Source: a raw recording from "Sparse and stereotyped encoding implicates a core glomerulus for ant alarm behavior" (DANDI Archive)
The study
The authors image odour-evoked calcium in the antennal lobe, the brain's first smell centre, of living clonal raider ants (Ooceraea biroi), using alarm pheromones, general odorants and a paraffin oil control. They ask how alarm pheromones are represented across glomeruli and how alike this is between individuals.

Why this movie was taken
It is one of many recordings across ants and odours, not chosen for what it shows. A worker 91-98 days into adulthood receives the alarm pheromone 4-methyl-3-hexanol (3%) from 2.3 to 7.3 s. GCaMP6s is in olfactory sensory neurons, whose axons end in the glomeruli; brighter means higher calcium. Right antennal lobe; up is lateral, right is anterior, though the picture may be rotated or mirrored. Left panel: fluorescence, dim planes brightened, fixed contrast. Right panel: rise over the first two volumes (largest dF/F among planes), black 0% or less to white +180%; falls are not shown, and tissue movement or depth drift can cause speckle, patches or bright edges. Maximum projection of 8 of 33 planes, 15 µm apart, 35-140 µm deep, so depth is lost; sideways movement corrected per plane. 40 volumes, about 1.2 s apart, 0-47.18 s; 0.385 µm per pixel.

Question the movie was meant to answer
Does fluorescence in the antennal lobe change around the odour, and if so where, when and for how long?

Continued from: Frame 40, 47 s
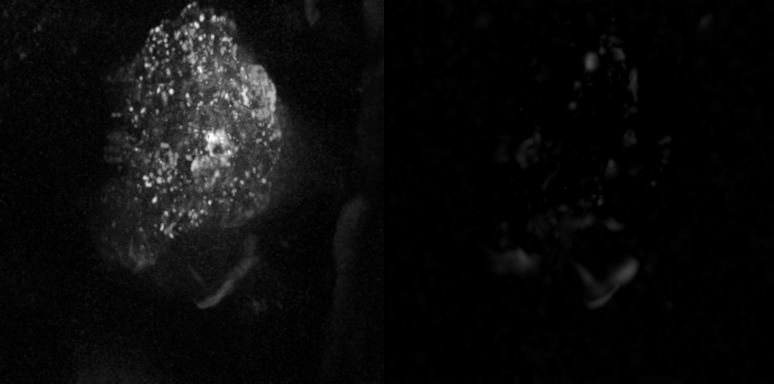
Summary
Olfactory sensory neurons send their axons to glomeruli in the antennal lobe, and spikes arriving there open calcium channels in the terminals, which GCaMP6s reports. Insect neurons sharing a receptor generally converge on one glomerulus, so an odour becomes a spatial pattern. At 0 s the terminals give only a resting signal. The pheromone arrives nominally at 2.3 s, and a faint rise appears at 6 s beside the large marginal glomerulus. By 7-8 s it is strong and compact, and a second, weaker rise has appeared with it about 33 µm away, in the dim neighbour of the brightest glomerulus. The strong site plateaus at about 10-11 s, saturating the map, after nominal odour offset at 7.3 s; the weak one peaks near 8 s. Both then fall slowly, the strong site with a time constant of about 13 s; at 22 s calcium is still clearly raised in both, at 34 s weak, broken signals remain, and by 47 s only a thin streak. Lingering odour, continued receptor firing or slow calcium clearance probably sustains this tail. The tissue shifts repeatedly, producing patches and edges elsewhere. No comparably strong rise appears elsewhere in the lobe. Related work also finds that only a few of about 500 glomeruli respond to alarm pheromones (PMC11265976).

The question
Yes, in part. Fluorescence rises after odour onset at one strong, compact site, one glomerulus or two adjoining ones, next to the large marginal glomerulus and anterior in the lobe if the stated orientation holds, and more weakly in a second glomerulus near the lobe's centre. The rise is clear at 7-8 s, highest around 8 s (weak site) and 10-11 s (strong site), still present at 12 and 22 s, weak at 34 s and near baseline by 45-47 s. Both sites respond at the same time and place in two other trials of this pheromone in this ant, one at a higher dose. A still weaker rise beside the second glomerulus, highest near 11 s, also recurs and is probable. The size of the true peak is hidden by saturation, and movement blurs the tail's end. Other weak patches cannot be separated from movement or spontaneous activity. Without the oil control in view, the movie cannot prove odour specificity or exclude weaker or unsampled glomeruli.

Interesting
1. The response starts about four seconds after nominal onset, outlasts the odour and decays over roughly thirty seconds, at two glomeruli that presumably receive different receptors. The same late start in other trials, ants and doses points to slow odour delivery, and the shared tail to lingering odour or slow clearance, though prolonged receptor firing could also keep an alarm signal active. The slow course is fairly sure, its cause is not. Measuring odour at the antenna while recording sensory spikes, and varying pulse length, would separate them.

2. The strong site has two ends and a weaker middle, clearest at 12 s. It could be one glomerulus with a terminal-rich shell, or two with similar tuning. In a second 3% trial from this ant one end falls to about half the other by 17 s, which leans towards two, but movement changes the shape and confidence is low. Finer depth sampling, then staining glomerular boundaries in the same brain, would decide.

3. Late, sustained rises appear without an odour-linked time course: a ring-like patch with a fainter neighbour across the lobe, steady from 19 to 33 s before fading, and a compact patch just beyond the strong site from 36 s to the end. Each starts within about one volume while nearby tissue does not brighten, so spontaneous calcium in those terminals is likely; newly exposed tissue is the alternative. Confidence is moderate. Clonal raider ant sensory neurons are known to fire spontaneously in pupae (PMC13733831). Repeated odour and oil trials with a calcium-insensitive reference fluorophore would test this.

